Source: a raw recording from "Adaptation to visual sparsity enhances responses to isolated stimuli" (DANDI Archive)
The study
The authors use two-photon imaging of genetically targeted motion-vision neurons in living, head-fixed Drosophila viewing light and dark patterns. They ask whether and how responses in the ON (brightening) and OFF (darkening) pathways depend on stimulus sparsity, that is, whether contrast changes are rare and isolated or dense.

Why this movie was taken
It is one of many recordings across cell types; this one is of Mi1, ON-pathway medulla cells, expressing GCaMP6f (brighter = more calcium; listed genotype +;UASGC6f;R19F01) in a female 2-7 days old. One optic-lobe plane, excited at 930 nm. Top panel: fluorescence. Bottom: difference from each pixel's clip median (grey none, white brighter, black dimmer). The clip is the first minute of 7 min: 195 frames, 0 to 59.69 s, each averaging 4 raw frames (about 0.31 s at the stated 13 frames/s; the file also carries a conflicting rate of 3). Stimulus identity and times, and spatial scale, are not recorded. Background was subtracted and the image smoothed; contrast is fixed. No further motion or bleaching correction was made. Paired black and white edges may be tissue motion, faint stripes stray stimulus light, speckle photon noise. Orientation may be rotated or mirrored. The clip was not chosen for its content and may be uneventful.

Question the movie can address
Does Mi1 calcium signal change during this minute and, if so, where, when and in which direction?

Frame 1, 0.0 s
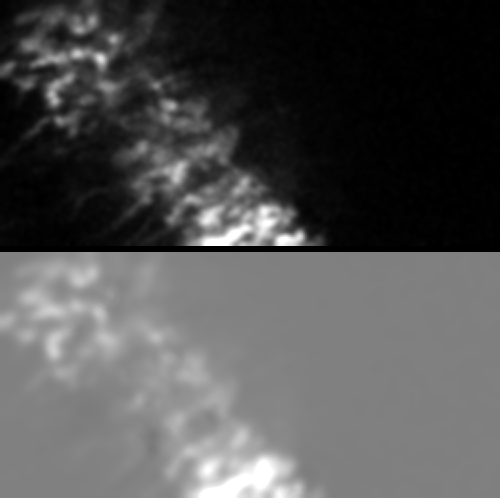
Mi1 neurons repeat roughly once per column across the fly's medulla, so a band of their arbors amounts to a strip of the retinal map. From other work, photoreceptors drive L1, which signals OFF by releasing inhibitory glutamate; brightening relieves that inhibition, Mi1 depolarises and calcium enters. L1 does not act alone: glutamate-gated and GABA-gated chloride channels both contribute to Mi1's ON response, which survives loss of the glutamate channel from Mi1 itself [PMC6845231]. Mi1 then releases acetylcholine onto T4 dendrites in layer M10, the first direction-selective cells of the ON pathway. The study asks whether such responses depend on how sparse the contrast changes are.

Here the arbors form an oblique band of knotted, bouton-like terminals, probably one medulla layer with neighbouring columns side by side. Thin neurites leave one flank, likely the shafts linking this layer to others; the layer itself cannot be identified with certainty.

At the start, most of the band sits above its own one-minute median, most strongly in the bright arbors at one end. Because this excess is nearly all positive, without matched dark edges, it fits raised calcium across many columns, perhaps after the scanning laser or display came on. Later bleaching or focus drift could give the same pattern, and resting brightness also reflects indicator level. The coming frames should help separate these.

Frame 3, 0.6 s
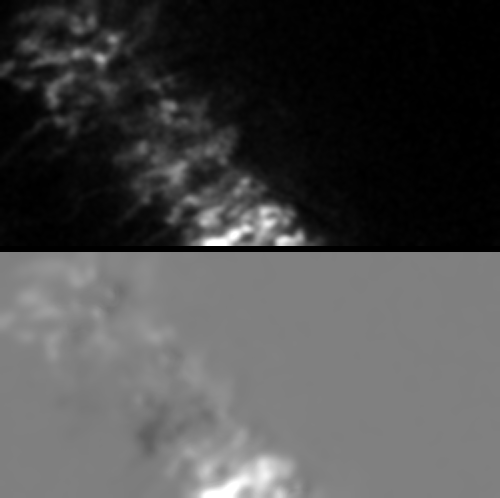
Mi1 arbors across the whole imaged strip lose signal together, most simply because calcium falls in many neighbouring columns at once. The band holds nearly steady through 0.3 s, then dims sharply by 0.6 s, in the boutons and the thin neurites alike. Part of the middle of the band drops below its one-minute median, while the brightest end dims but stays above it.

A hold followed by a fall within about one averaged frame argues against gradual bleaching as the main cause. The speed suits GCaMP6f after calcium entry stops. If the display darkened, L1 would release more glutamate, Mi1 would hyperpolarise and its calcium channels would close; a fading ON response would look similar. Without stimulus times, neither can be confirmed.

The arbors keep their shape and position, so sideways movement is unlikely, but a small focus shift or a change in laser power could also dim every column together.

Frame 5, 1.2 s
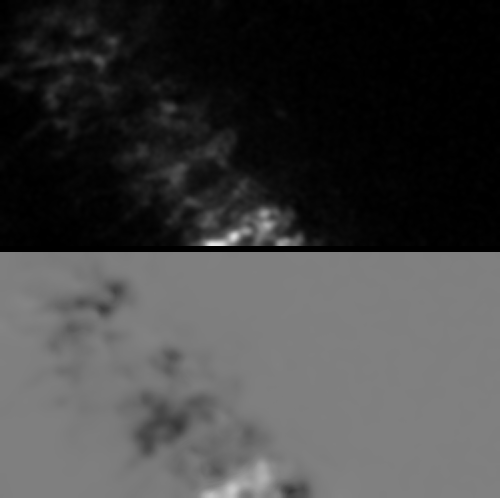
Calcium in the Mi1 arbors keeps falling, as expected if entry has stopped and pumps and exchangers are clearing what remains. The boutons and thin shafts dim clearly by 0.9 s, then fade further, apparently by less, by 1.2 s. This corrects the earlier impression of a fall within one averaged frame: the loss spans about three, an easing decline that fits calcium clearance and GCaMP6f unbinding better than an instantaneous drop in laser power.

Most of the imaged columns now sit below their own one-minute median, most strongly in the middle of the strip. Those arbors must therefore be brighter in about half the clip or more, so permanent bleaching cannot be the main cause here. The core of the brightest end stays above its median, although one flank drops below, so the columns do not share one baseline. Local stimulus history could explain this, as could uneven focus drift. If calcium is truly low, Mi1 is probably releasing less acetylcholine onto T4.

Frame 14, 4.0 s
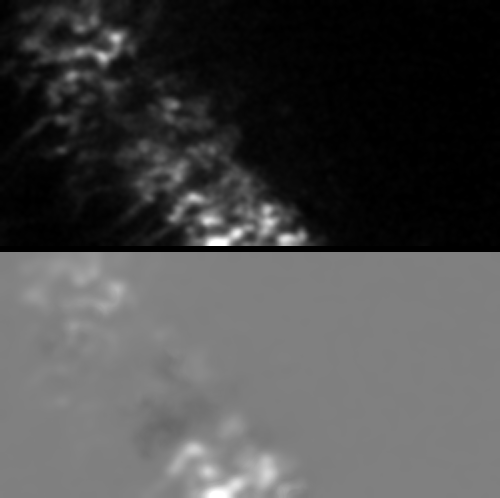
Mi1 arbors regain calcium across the whole imaged strip, reversing the earlier fall. Boutons and shafts stay dim through about 2.5 s, brighten by 3.1 s, and are much brighter by 3.7 s. By 4.0 s the arbors next to the brightest end rise well above their one-minute median, as do those at the opposite end, while part of the middle recovers but stays slightly below its own. The columns therefore share a rise but differ in size, as expected if each Mi1 reads its own point of the visual field plus a change common to many.

Brightening that eases L1's glutamatergic inhibition would produce this; the rise lasts about a second, longer than GCaMP6f needs to respond to one brief step, so input was probably sustained or repeated. The recovery rules out permanent bleaching as the cause of the earlier dimming. Some fine outlines differ from 1.2 s, so a small focus shift may contribute.

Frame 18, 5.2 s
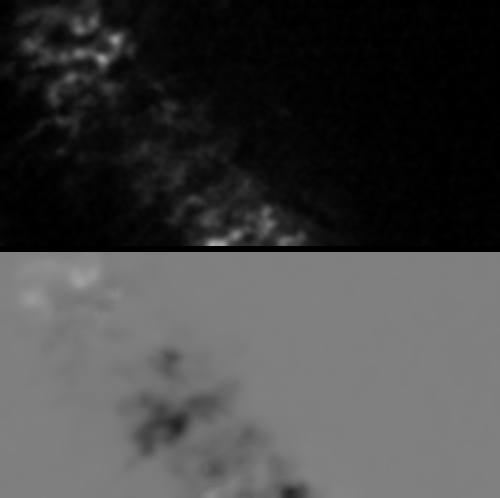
Calcium in the Mi1 arbors jumps, peaks and falls again, but the columns do not respond equally. Between 4.0 and 4.3 s, arbors at the end opposite the brightest one gain most, reaching about two to three times their median, and the middle clusters nearest them rise above theirs. The brightest end, already high, gains little more, and only the compact middle core stays below its median. Every region then dims, fastest by 4.6 s and more gradually to 5.2 s, an easing decline like the first one that fits calcium extrusion and GCaMP6f unbinding once entry drops.

By 5.2 s the middle columns have faded furthest and their shafts are almost lost, whereas part of the late-rising end remains above its median. A laser-power change would scale all arbors together, so these differences favour local input, probably light and dark reaching neighbouring points of the retinal map at different times. Darkening, or adaptation after brightening, could end the response. The bouton pattern holds its position, arguing against sideways motion, though uneven focus drift remains possible.

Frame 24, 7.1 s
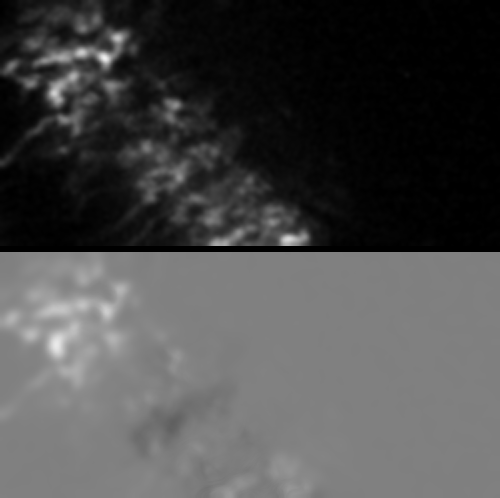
Calcium rises again in the Mi1 arbors, but this time in separate local steps. At the end that rose late in the previous response, a few bouton clusters brighten first, clearly by 5.8 s, while arbors right beside them fade. The middle columns follow, mostly between 6.2 and 6.5 s, and their shafts reappear with them. At 7.1 s the late-rising end jumps broadly above its median, while the originally brightest end has barely changed for half a second, apart from one bouton group at its edge, and the middle has almost levelled off, its core still below its median.

Neighbouring arbors moving in opposite directions, and regions starting about a second apart, are hard to explain by laser power and favour local input. Light increments probably reach different retinal points at different times, each easing L1's inhibition of its own Mi1. The order is not a simple sweep along the strip, so it fits patchy, changing contrast better than one passing edge. Boutons shift only slightly, though slight focus change could still add to the differences.

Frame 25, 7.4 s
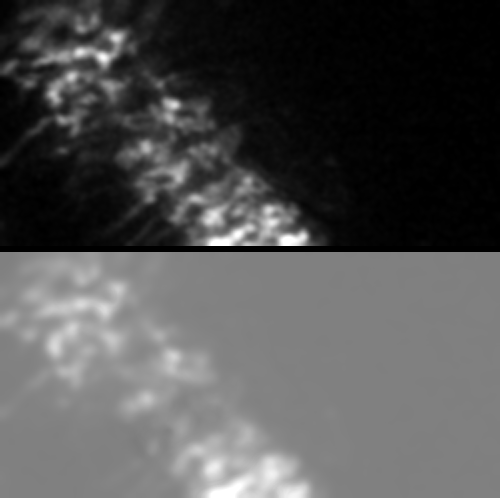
Calcium now surges at the originally brightest end of the Mi1 strip, about one averaged frame after the broad jump at the opposite end. In 0.3 s its boutons go from near their median to more than twice it. The middle columns also resume rising: the core that was below its median climbs slightly above it, nearby bouton clusters rise well above theirs, and the shafts become clearer. The opposite end gains unevenly: the clusters that jumped most by 7.1 s have almost stopped, a few spots dim slightly, and others still climb by a quarter or more.

One end surging just after part of the other has levelled off argues against laser power and suggests brightening reached these retinal points at slightly different times or strengths. A shared ON input scaled differently by each column's recent history could look similar. If the calcium reflects depolarisation, many neighbouring Mi1 cells are probably now exciting T4 together.

Arbor outlines look crisper than at 7.1 s, so a small focus change or less movement may contribute, but sharpening alone would not produce such a broad gain.

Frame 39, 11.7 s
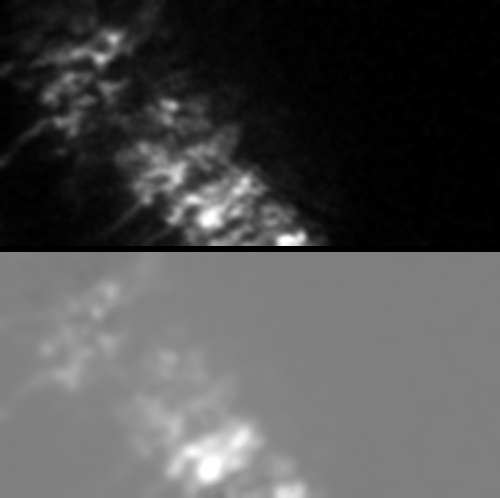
Calcium in the Mi1 strip falls in most places, ending the shared surge, and then settles into raised plateaus, highest in one local patch. By 8.0 s both ends have dimmed, too fast for bleaching and again consistent with calcium clearance after entry drops. The middle core dips only at 7.7 s, then climbs past its surge level and holds about 50% above its median. From about 8.9 s a compact group of boutons just inside the originally brightest end gains signal, reaching about twice its median by 9.5 s and more than that at 11.7 s, while most arbors at the very end remain much dimmer than at 7.4 s. The opposite end recovers around 9.8 s, then eases but stays partly raised.

This contrast between close neighbours is the clearest sign so far of local drive, probably brightening confined to a few retinal points. From other work, Mi1's calcium response to a 5 s flash peaks, then decays within 2 s to a plateau [PMC6845231], so steady local light could hold these columns up without repeated increments. The boutons hold their positions, so sideways motion is unlikely, though slight focus change could alter individual arbors.

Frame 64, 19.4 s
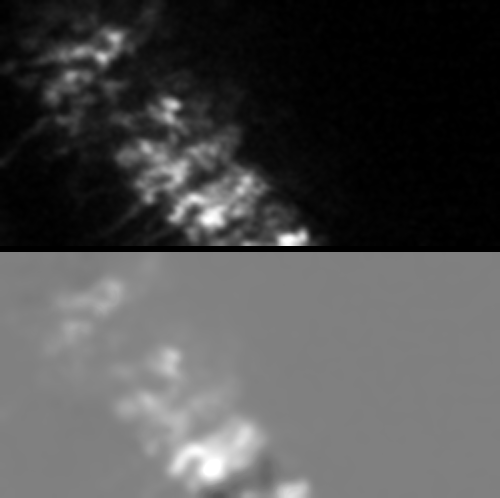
Mi1 calcium surges briefly along the strip again, on top of a patch that stays high for the whole interval. The originally brightest end leads: arbors between the patch and the strip's end reach nearly twice their median at 12.9 s, and the opposite end follows at 13.2 s, jumping to more than twice its own as the first end fades. This reverses the order of 7.1 to 7.4 s, about six seconds earlier, so a bright feature may have crossed the retinal map the other way.

The opposite end then falls to about baseline at 14.2 s, recovers by 15.4 s, and is strong again from about 17 to 19 s before fading. The arbors that led drop below their median by 18.5 s. From about 15.4 s, a small bouton cluster and one flank of the middle settle near twice their median.

The patch has now been raised for about ten seconds, longer than calcium or GCaMP6f would linger after one brief increment. Steady or repeated local brightening could maintain it. Its dim neighbours may see darkness, or receive GABA feedback from C2, which restrains Mi1 in other work [PMC13211874]. However, light and dark changes side by side that persist this long could also come from slow focus drift, so the plateau is weaker evidence for local drive than the rapid changes.

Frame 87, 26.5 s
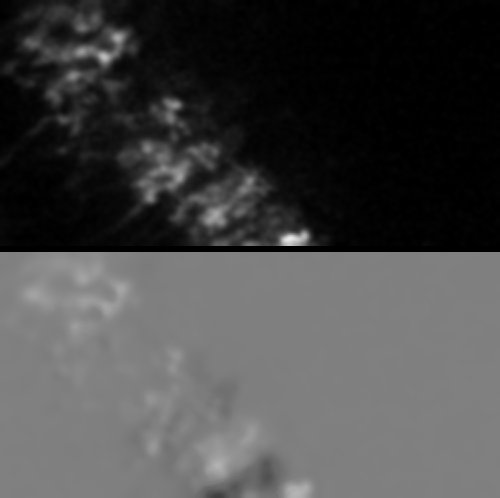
Two more brief surges interrupt the Mi1 plateaus, and the second coincides with the end of the patch's long activity. At 19.7 s the opposite end and the middle clusters gain together while the brightest end hardly changes; they then dim, and by 20.9 s the patch has lost about 40% of its excess. The opposite end falls well below its median by 21.8 s and recovers by 22.8 s. At 25.5 s the middle and patch gain again, and at 25.8 s the opposite end jumps, its outermost arbors to about three times their median, as the middle and patch already fade. By 26.5 s the patch, raised for about 16 seconds, is near baseline and the very end is far below.

The surges now come about six seconds apart, and the last ran from middle and patch toward the opposite end, as at 12.9 to 13.2 s. That favours a repeating stimulus over spontaneous fluctuation. Brightening probably ended at the patch, letting inhibition return and calcium clear. Its dim neighbours reach about baseline from 22.5 to 25.2 s while it is still high, so its activity alone does not keep them low.

The abrupt loss makes slow focus drift a poorer explanation for the plateau's end, though the arbors shift sideways together around 25.5 s, making fine edges unreliable.

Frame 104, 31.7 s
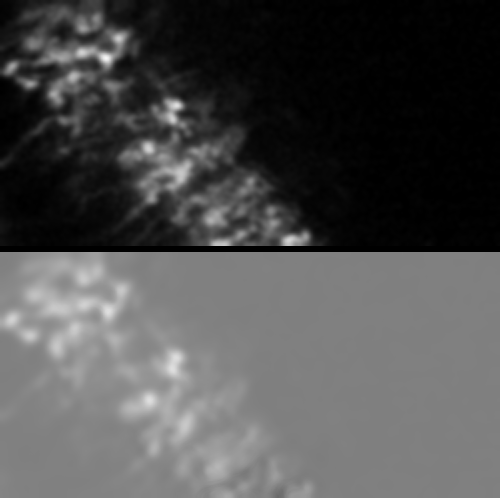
Mi1 calcium now passes through local groups of columns before surging across most of the strip. The formerly long-lasting patch stays near or slightly below baseline until about 29 s. Calcium meanwhile concentrates in a compact bouton group at the opposite end, clear by 28.0 s and strongest at 28.6 to 28.9 s, while the outlying arbors there fade. The middle columns rise with it and outlast it at 30.2 s; by 30.5 s the patch is brightening again as the end group wanes. This overlapping order could reflect a bright feature moving over the retinal map, or unrelated local increments.

From 31.1 s the middle gains, and at 31.7 s, about six seconds after the last surge, the opposite end jumps, its far arbors to more than three times their median, and the shafts reappear. The originally brightest end gains least. Widespread brightening that eases L1's inhibition would explain this. The arbors shift slightly sideways together, but the gains are nearly all positive and the same bouton pattern simply brightens, so motion cannot account for them, though a focus change could contribute.

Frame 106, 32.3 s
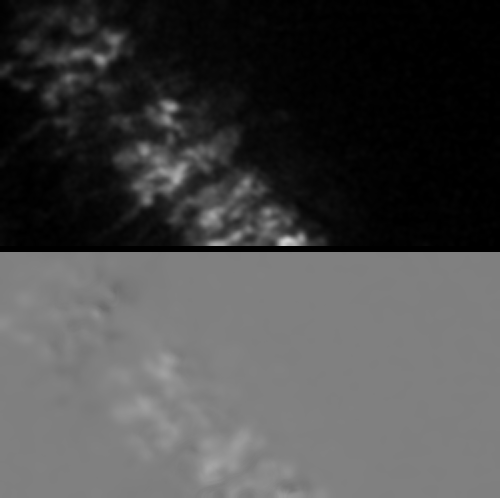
The surge ends as a staggered event: Mi1 calcium falls first at the strip's opposite end while still rising at the originally brightest end. By 32.0 s the opposite end has lost much of its excess and the middle is fading, yet the long-lasting patch and the arbors beyond it climb well above their medians. By 32.3 s every region has dropped: both ends sit near baseline, and the patch and middle stay modestly raised.

The originally brightest end, which I said gained least, was therefore partly just late. The opposite end also led at 7.1 to 7.4 s, whereas the surges at 12.9 to 13.2 s and 25.5 to 25.8 s ran the other way. Surges about six seconds apart that reverse direction fit a bright feature crossing the retinal map back and forth, though other repeating sequences could do this. Where brightening ends, L1's inhibition probably returns and calcium clears.

The arbors also shift slightly together sideways, leaving paired edges at both ends, so fine differences there are unreliable; such a small shift cannot explain the broad dimming.

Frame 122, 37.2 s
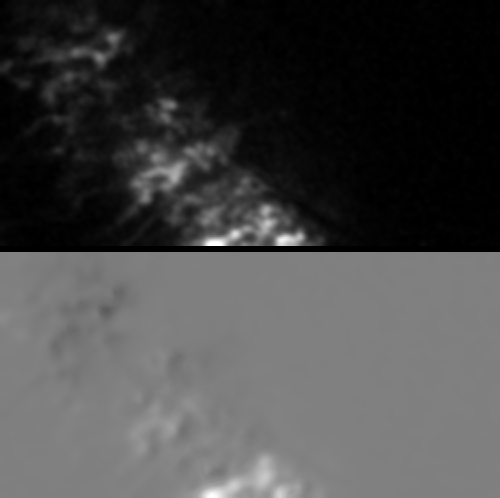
Mi1 calcium drops across most of the strip, then builds up at the originally brightest end, reversing the earlier pattern: the arbors at the very end become active while the formerly long-lasting patch beside them stays quiet. By 33.2 s both ends and the patch fall far below their medians, completing the surge's decay. The middle columns recover first, to about baseline by 33.5 to 33.8 s and slightly above by 34.8 s. The very end rises from 34.5 s and keeps gaining to 37.2 s, while the patch only climbs back to about baseline from 35.1 s and stays there. The opposite end stays mostly at or below baseline.

A climb lasting nearly three seconds suggests sustained or repeated local brightening that relieves L1's inhibition, with the patch probably seeing less light or receiving surround inhibition. Their exchange of roles argues against a fixed difference in indicator level or excitability. Boutons inside the imaged edge brighten in place, so movement into view cannot explain it all, although paired edges in the middle at 37.2 s suggest a small tissue shift there.

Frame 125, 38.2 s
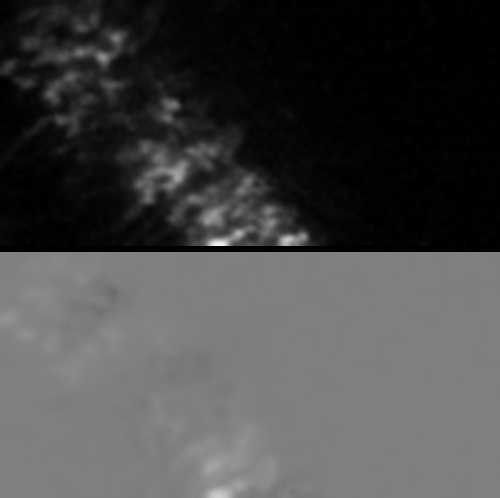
Calcium surges along the Mi1 strip again, about six seconds after the last surge and in the reverse order. By 37.5 s the originally brightest end, the formerly long-lasting patch and the middle columns all climb well above their medians, along with the shafts and the nearest arbors of the opposite end, whose far arbors stay at or below baseline. By 37.8 s those far arbors jump to more than twice their median, as the originally brightest end and patch already fade. By 38.2 s the opposite end and middle are mostly back near baseline, with a modest excess left in the patch and part of the brightest end.

This graded spread between neighbours suggests brightening crossed the retinal map the other way, relieving L1's inhibition of successive Mi1 cells, though separate local increments remain possible. It matches the order of 12.9 and 25.5 s and strengthens the idea of a feature that reverses direction between crossings. The patch's quick recruitment shows its earlier quiet was reversible. The arbors shift slightly together, but the same bouton pattern brightens in turn, so motion cannot explain the wave, and laser power would not stagger it.

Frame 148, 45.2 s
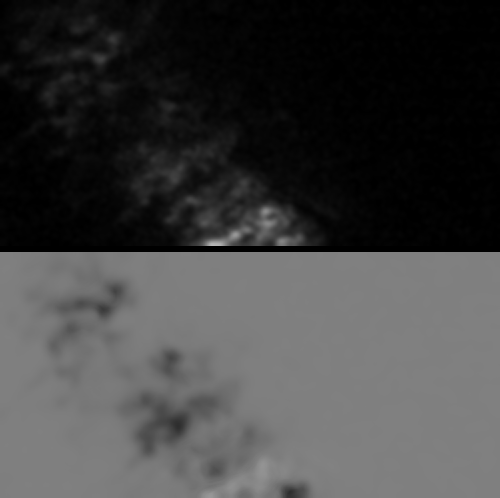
Mi1 calcium first becomes concentrated at the originally brightest end, then rises briefly along the strip and collapses. By 39.4 s most columns sit below their medians as the last surge clears. The very end gains from 40.6 s and stays strongly raised through 44.0 s, whereas the formerly long-lasting patch rises only briefly, around 41.2 to 41.5 s. A small cluster at the opposite end rises modestly, beside boutons that stay below their medians. Sustained or repeated local brightening could hold the very end active while its neighbours receive shorter increments.

The middle columns fade from 43.1 s. At 44.0 to 44.3 s a smaller surge, again about six seconds after the last, lifts the opposite end and brings the middle back near its median while the very end peaks at about twice its own. By 45.2 s the middle and the opposite end are far below their medians, their shafts almost lost, and the very end keeps no excess. Darkening would do this by increasing L1's inhibition; from other work, Mi1's own response also has a slow OFF phase after its fast ON phase [PMC13211874]. The arbors shift sideways together at 44.6 to 44.9 s, so focus change could contribute to the shared drop.

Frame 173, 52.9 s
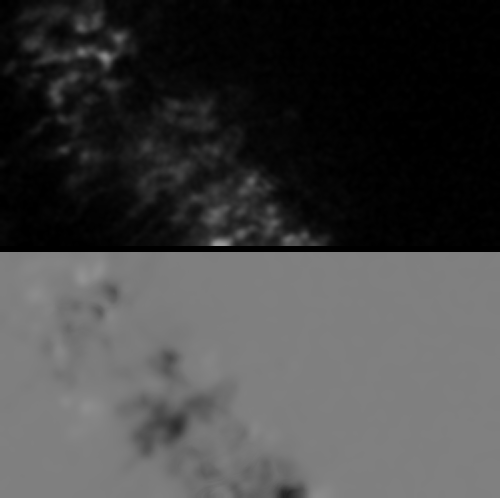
Mi1 calcium stays low through most of the middle columns while short responses occur around them. A compact bouton group between the middle and the opposite end surges at 49.2 s, along with arbors on the neurite-bearing flank; the columns beside them stay far below their medians. At 49.8 to 50.2 s a wider surge follows, about six seconds after the last: the originally brightest end recovers slightly above its median, then the opposite end jumps to about one and a half to two times its own, and the middle core gains only partly. By 50.8 s most of the strip has fallen again. Brightening probably eased L1's inhibition across many retinal points, with the brightest end slightly ahead.

By 52.3 s the formerly long-lasting patch partly recovers, while the originally brightest end dims by 52.9 s, so their activity separates again. The middle's deficit of nearly eight seconds could reflect sustained darkness or surround inhibition. Slow focus drift could add to it, but the same bouton pattern remains faintly visible and is no dimmer than in the troughs near 2 and 5 s, from which it recovered, so a return to low calcium is the simpler reading.

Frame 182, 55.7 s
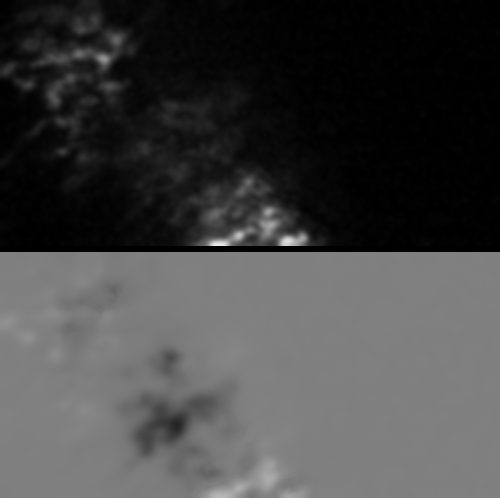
Mi1 activity passes from the opposite end of the strip to the originally brightest end, while the middle columns between them stay quiet. Boutons at the opposite end rise above their medians by 53.5 s and peak near 53.5 to 53.8 s, then waver and return to about baseline by 55.4 s. The originally brightest end stays low at first, gains from 54.8 s and rises above its median by 55.7 s, as the adjoining long-lasting patch recovers but remains below its own. Brightening probably relieved L1's inhibition at these two retinal regions in turn. Because the middle never joins, separate local increments fit better than one bright feature sweeping the strip.

The middle's deficit now exceeds ten seconds, so sustained darkness, surround inhibition or focus drift all remain possible. The edge bouton group at the very end, dark since about 50.8 s, brightens with its neighbours, so it is responding again; nearby bright boutons also sit slightly further inward, so returning tissue may contribute. The broad, nearly all-positive gain around it still favours a real calcium rise.

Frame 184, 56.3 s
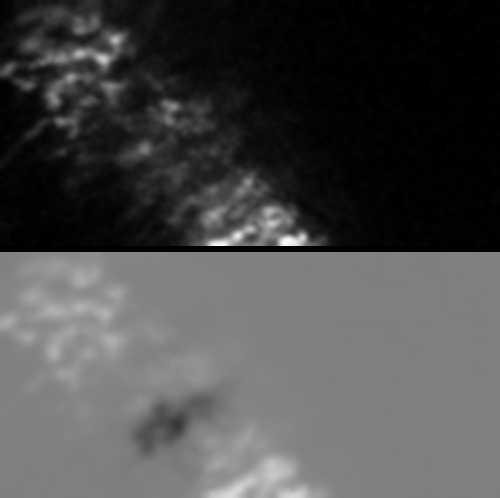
Mi1 calcium surges at both ends of the strip, about one averaged frame apart. By 56.0 s nearly every arbor at the opposite end jumps well above its median, with its thin shaft, while the originally brightest end pauses or dips slightly. By 56.3 s the opposite end has lost much of that gain, whereas the originally brightest end and the adjoining long-lasting patch climb strongly. The surge again comes about six seconds after the last, and its order repeats that of 7.1 to 7.4 s and 31.7 to 32.0 s and reverses that of 50 s. A bright feature crossing the retinal map in alternating directions is therefore plausible, although the earlier start at the brightest end argues against one simple sweep.

The middle columns no longer stay silent as a group: two bouton clusters nearest the opposite end recover by 56.0 s to about baseline or slightly above. The compact core remains about half below its median, yet it nearly doubles from its own low level, so its Mi1 cells still respond. Local darkness or surround inhibition probably keeps its starting level low; partial loss of focus could add to this. The arbors shift slightly sideways together, but the gains are nearly all positive and the bouton pattern is unchanged, so motion cannot explain the surge.

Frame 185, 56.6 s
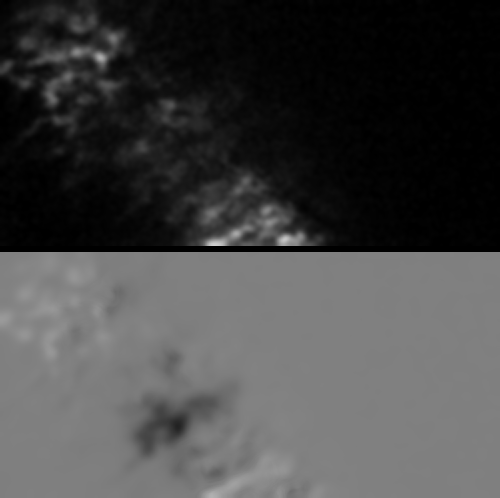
Calcium now falls along the whole Mi1 strip, ending the two-ended surge within about one averaged frame of its peak at the originally brightest end. That end loses most of its excess, keeping only a streak of boutons above their medians, while the adjoining long-lasting patch drops slightly below baseline. The opposite end continues the decline it had already begun and holds a modest excess, mostly in its far arbors. If brightening ended, L1's glutamatergic inhibition would return, Mi1 calcium channels would close, and extrusion plus GCaMP6f unbinding could produce this speed.

The middle clusters that had just recovered lose nearly half their signal and both fall below their medians again, so their recovery was a brief response, not an end to the deficit. The compact core gives back its gain and returns almost to its earlier low. Middle boutons lose proportionally more than either end, which a simple laser-power drop would not produce. The arbors also shift slightly sideways, making fine edges unreliable, and a focus change could add to the dimming.

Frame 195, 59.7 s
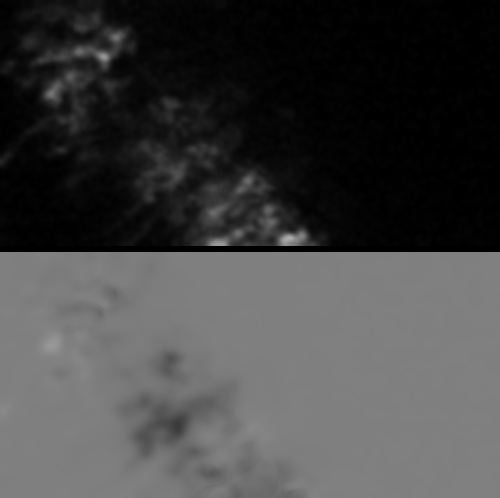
Mi1 calcium finishes clearing along the strip, then returns region by region. By 57.2 s most arbors have fallen to or below their medians. The compact middle core starts recovering by 58.2 s, and by 58.8 to 59.1 s its knotted boutons and shafts are visible again, while the long-lasting patch beside it is still dim at 58.8 s. The opposite end rises at 58.8 s, peaks near 59.1 s and fades by 59.7 s except for one bouton cluster, just as the patch climbs to about a quarter below its median.

Separate local brightenings, each easing L1's inhibition, probably explain this staggered order better than laser power would. The core stays about half below its median but less deeply, so its silence was at least partly reversible; boutons returning to focus could also contribute.

Over the minute, Mi1 calcium repeatedly rises and falls, in strip-wide surges about six seconds apart and in longer local plateaus. The strip's average falls by about half from the first to the last twenty seconds, mostly in the middle and patch, while the surges at the opposite end's far arbors stay as bright as at the start, so general bleaching is not the main cause. Without stimulus times, its link to contrast sparsity remains untested.

